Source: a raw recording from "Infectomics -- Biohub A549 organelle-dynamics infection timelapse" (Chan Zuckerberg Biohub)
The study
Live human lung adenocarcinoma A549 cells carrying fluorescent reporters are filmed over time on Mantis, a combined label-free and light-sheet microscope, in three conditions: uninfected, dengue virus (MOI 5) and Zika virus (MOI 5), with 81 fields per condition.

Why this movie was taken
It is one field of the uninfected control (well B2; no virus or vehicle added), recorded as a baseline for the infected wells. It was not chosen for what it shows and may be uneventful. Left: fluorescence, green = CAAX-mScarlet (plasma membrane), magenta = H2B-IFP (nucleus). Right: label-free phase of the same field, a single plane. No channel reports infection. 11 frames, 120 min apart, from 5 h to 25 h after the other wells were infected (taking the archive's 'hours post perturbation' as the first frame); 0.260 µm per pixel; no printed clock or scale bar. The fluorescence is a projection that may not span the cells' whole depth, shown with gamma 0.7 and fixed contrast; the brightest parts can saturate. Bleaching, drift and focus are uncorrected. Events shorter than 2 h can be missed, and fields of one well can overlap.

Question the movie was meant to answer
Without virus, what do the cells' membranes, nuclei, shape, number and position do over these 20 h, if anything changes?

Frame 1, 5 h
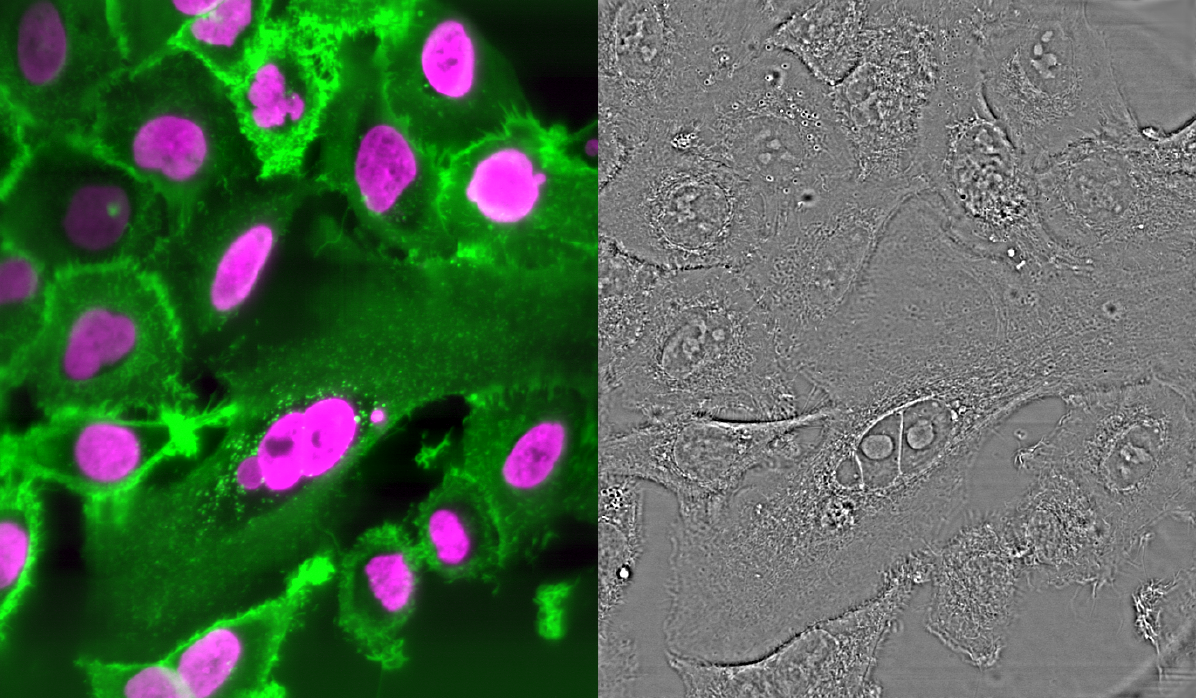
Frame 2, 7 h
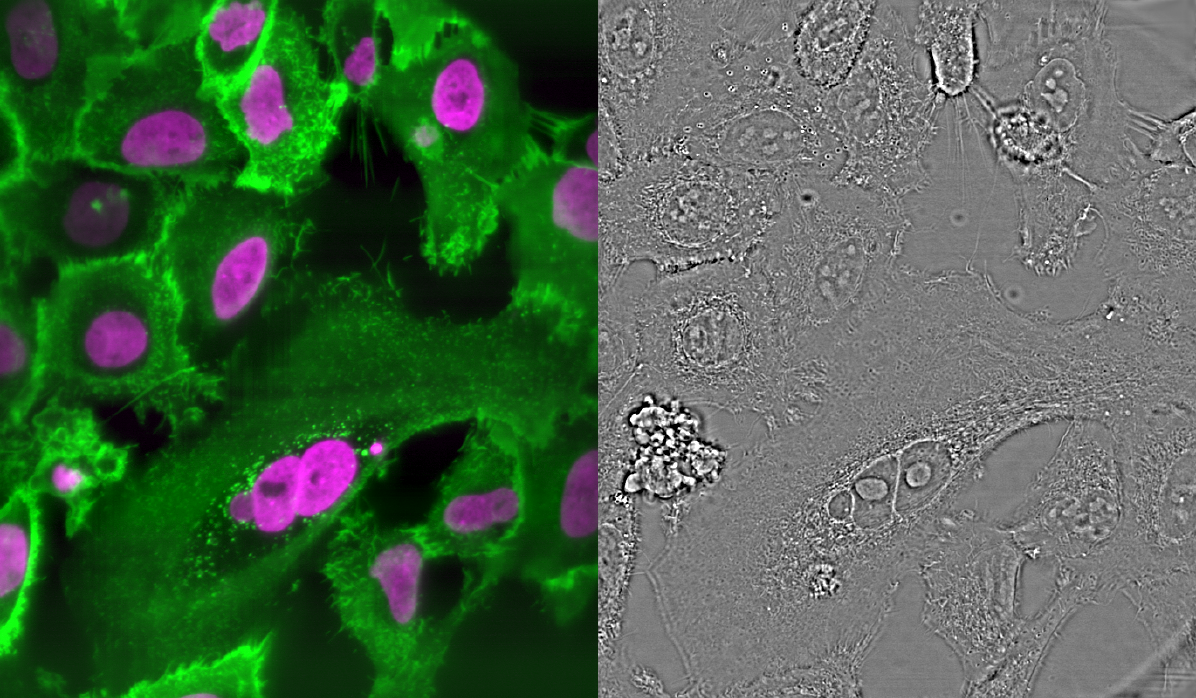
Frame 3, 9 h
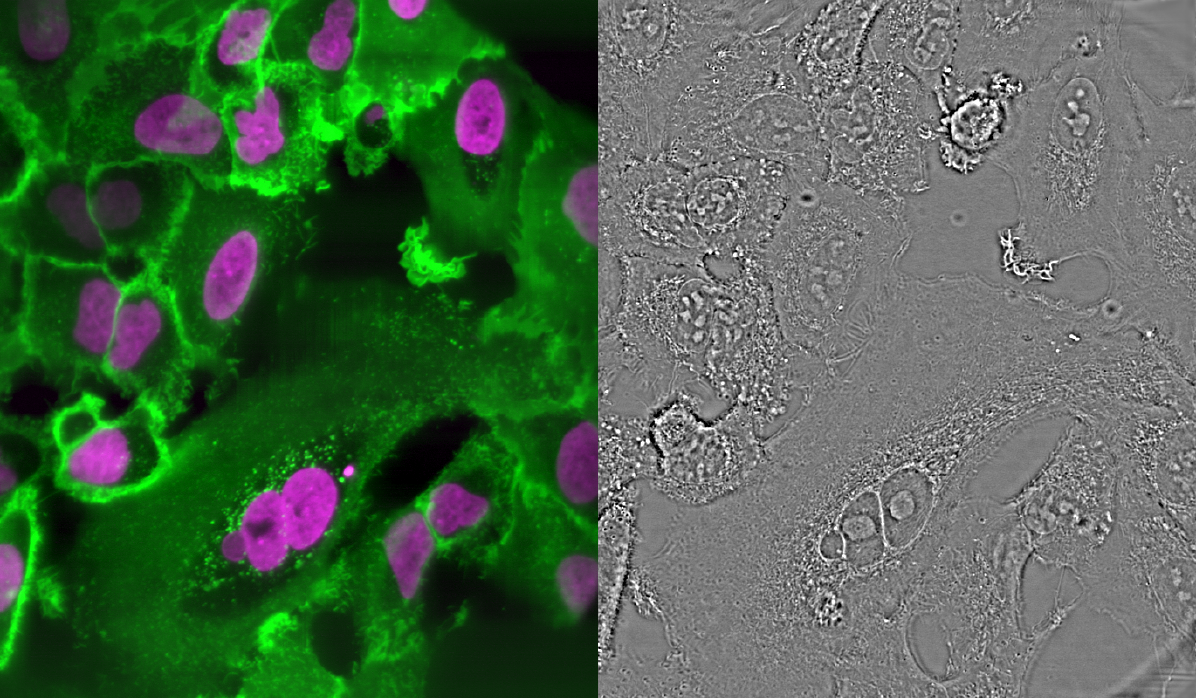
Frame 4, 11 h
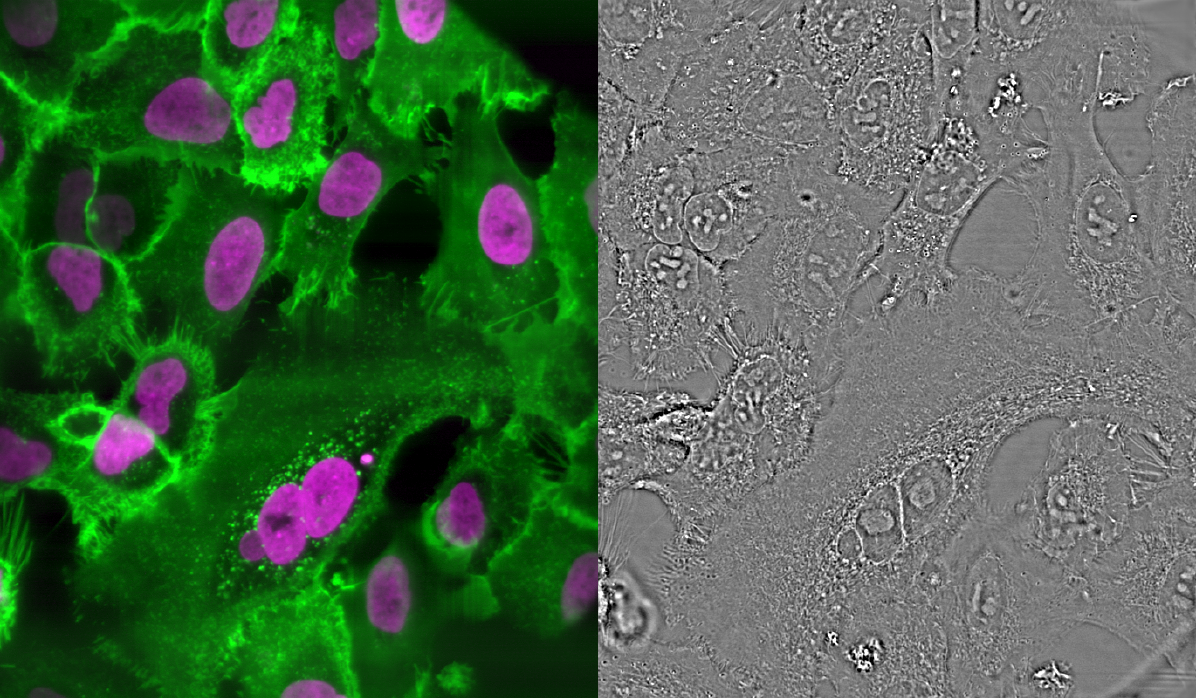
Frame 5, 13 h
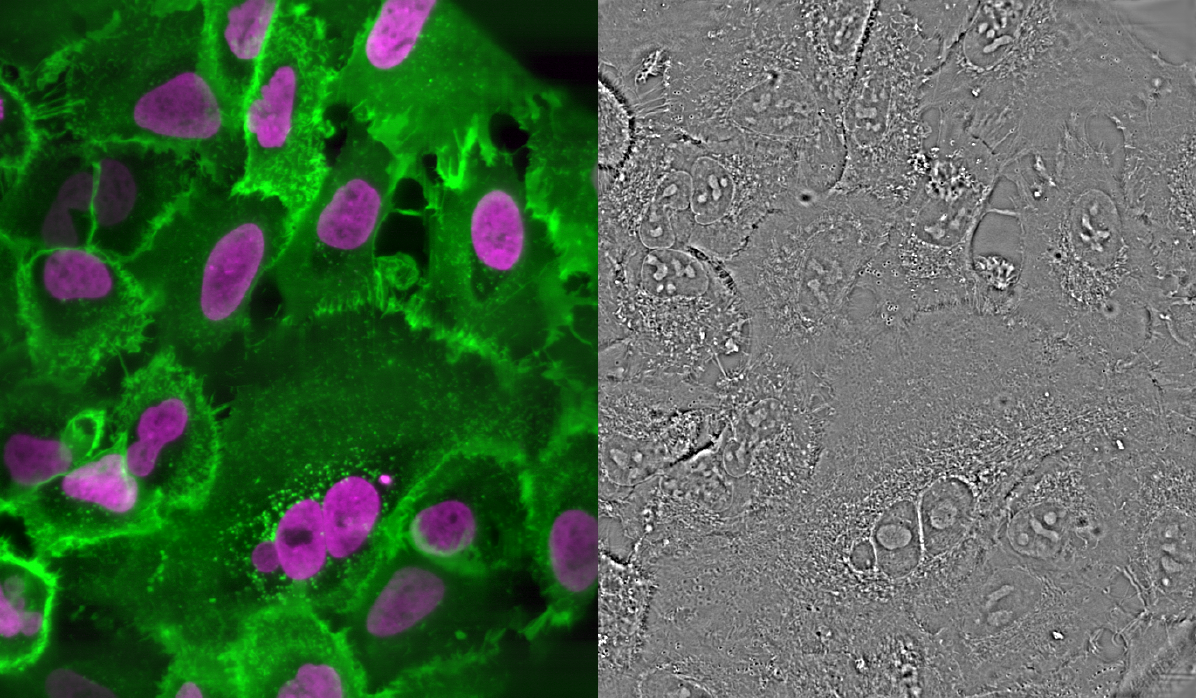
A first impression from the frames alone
A cluster of reversible retractions in the first intervals, without virus. Seen: between 5 and 7 h one cell becomes a cluster of blebs, a granular body rounds up nearby, a tapered cell pulls back on long fibres, and a gap opens. By 11 h the probable descendants of the first two are flat again with full nuclei. Later frames hold isolated retractions but no such cluster, apart from two probable mitoses at 25 h. Inference: a shared trigger is possible, such as transfer to the stage, a temperature or CO2 change, a medium change or the first light exposures. Coincidence is the alternative. If it is a handling pulse, infected wells could show early rounding that has nothing to do with virus.

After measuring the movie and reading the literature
Uninfected cells briefly round up, then flatten again
In a virus-free dish two lung cancer cells pulled in and blebbed between 5 and 9 hours and then flattened again with whole nuclei, but only one of three other fields showed a similar group, and that was later, so a shared handling shock is neither shown nor excluded.

The decisive tests of a shared trigger (all 81 fields, stage logs, a well first imaged later) could not be run. What remains is a real observation and an open cause.

The left cell is flat at 5 h, a ball of blebs at 7 h, and followed by a flat cell with one full nucleus at 9 h. The upper-right cell is granular at 5 h, rounded at 7-9 h, and followed by a flat cell at 11 h. Their H2B totals return to 0.66 and 0.53 of the start. Cells that stayed flat gave 0.54-0.78 at 9 h (five) and 0.58-0.74 at 11 h (four), so this supports survival without division but does not prove it. The tapered cell and the gap are also there.

Could the projection have made this? It could explain the shrunken nuclei: a rounded cell may lift its nucleus out of the projected depth, and a dividing pair elsewhere also loses and regains H2B signal. It cannot explain the rounding, which the single-plane phase image shows independently. Registration is stable to 1 px.

Does it repeat? None of three other fields of the well has a cluster at 7 h. One, 008002, has four rounded cells at 11 h, when the main field had recovered; the area is flat again at 13 h. Neither infected field opened shows a cluster at 7 h; their largest blebbing comes at 21-25 h.

One measurement goes against my reading. Pooling four uninfected fields, rounded non-mitotic cells make up 9 of 141 cell-frames at 7-11 h and 4 to 7 of 375 later. That is an early excess. But all nine come from two fields, the two peak at different hours, cells in a cluster are not independent, and I sorted them unblinded. The monolayer is also more open early, although the most open field has no early cluster.

Median nuclear H2B fell 22-49% between the first two frames in all six movies, with little change in the membrane channel. That looks like bleaching or an exposure change. As every field had it and most had no cluster, first light alone is not a sufficient trigger.

I favour local, unsynchronised loss of adhesion and respreading (65%, inferred) over a handling pulse (20%). The nearest paper opened, PMC10165398, describes enzyme-induced interphase rounding with retraction fibres and respreading. Only an untreated A549 instance is left as new. In practice, one rounded, blebbing cell is not by itself evidence of virus or death.

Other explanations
1. Handling, temperature, medium or first-light pulse: about 20%. For: the pooled early excess; the H2B drop in 6 of 6 movies shows an optical change. Against: 007004 and 002003 show no rounded non-mitotic cell in frames 1-4 by this score; Zika 003005 and dengue 008007 show none in frames 2-4 (0 of 60 cell-frames), though the score misses a rounded body at the left edge of the Zika field at 9-13 h; the two affected uninfected fields peak at 7 and 11 h. Decisive tests (81 fields, stage log, late-started well) could not be run.
2. Mitotic rounding of the two main cells: about 5%. A true division (007004, 13 h) shows two condensed plates then two nuclei. Each main cell is followed by one nucleus. H2B totals fit but do not prove it.
3. Death and replacement by a neighbour: about 5%. For: small bright H2B at 7 h, a CAAX ring without visible H2B and granular residue left behind, 2 h gaps. Against: successor position and H2B.
4. Transient apoptosis-like state with recovery (anastasis): about 5%; needs a caspase reporter.

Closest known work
Nearest: PMC10165398 (passages opened). Interphase HeLa cells round after partial loss of adhesion, leave retraction fibres and can respread. Same: interphase rounding, fibres, recovery. Different: enzyme-induced and chosen to avoid blebbing; here untreated A549 with blebs. Left as new: only an untreated instance, with no mechanism.
PMC4807848 (passages opened): rapidly rounded cells store excess surface in bleb-like protrusions; mostly modelling.
PMC12738901 PhotoFiTT (passages opened): light can cause stress rounding, and temperature or media can give similar patterns, so dose and controls are needed.
PMC8718804 (abstract only): light alters PC3 cell motility.
PMC5655817, PMC6170572 (abstracts only): recovery after apoptotic blebbing.

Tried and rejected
Low-threshold phase area: rises with texture and confluence, so not a rounding score. Stricter phase-body detector: finds the bleb ball (area 8113) but misses the frame 2 granular body and smooth round cells; no field other than main peaks at 7 h by it except 008002, whose frame 2 area (3164) is largely a dark border between cells. Small-nucleus count: raw counts include many dim or partly segmented flat nuclei, so it was sorted by eye, unblinded. H2B halving as a test of division: kept only as supporting evidence because controls vary. Drift and repeated frames: none. Uninfected phase frames were all viewed; infected fields at 9 of 11 frames. The other 77 uninfected fields, stage logs and a late-started well were not available or not opened.

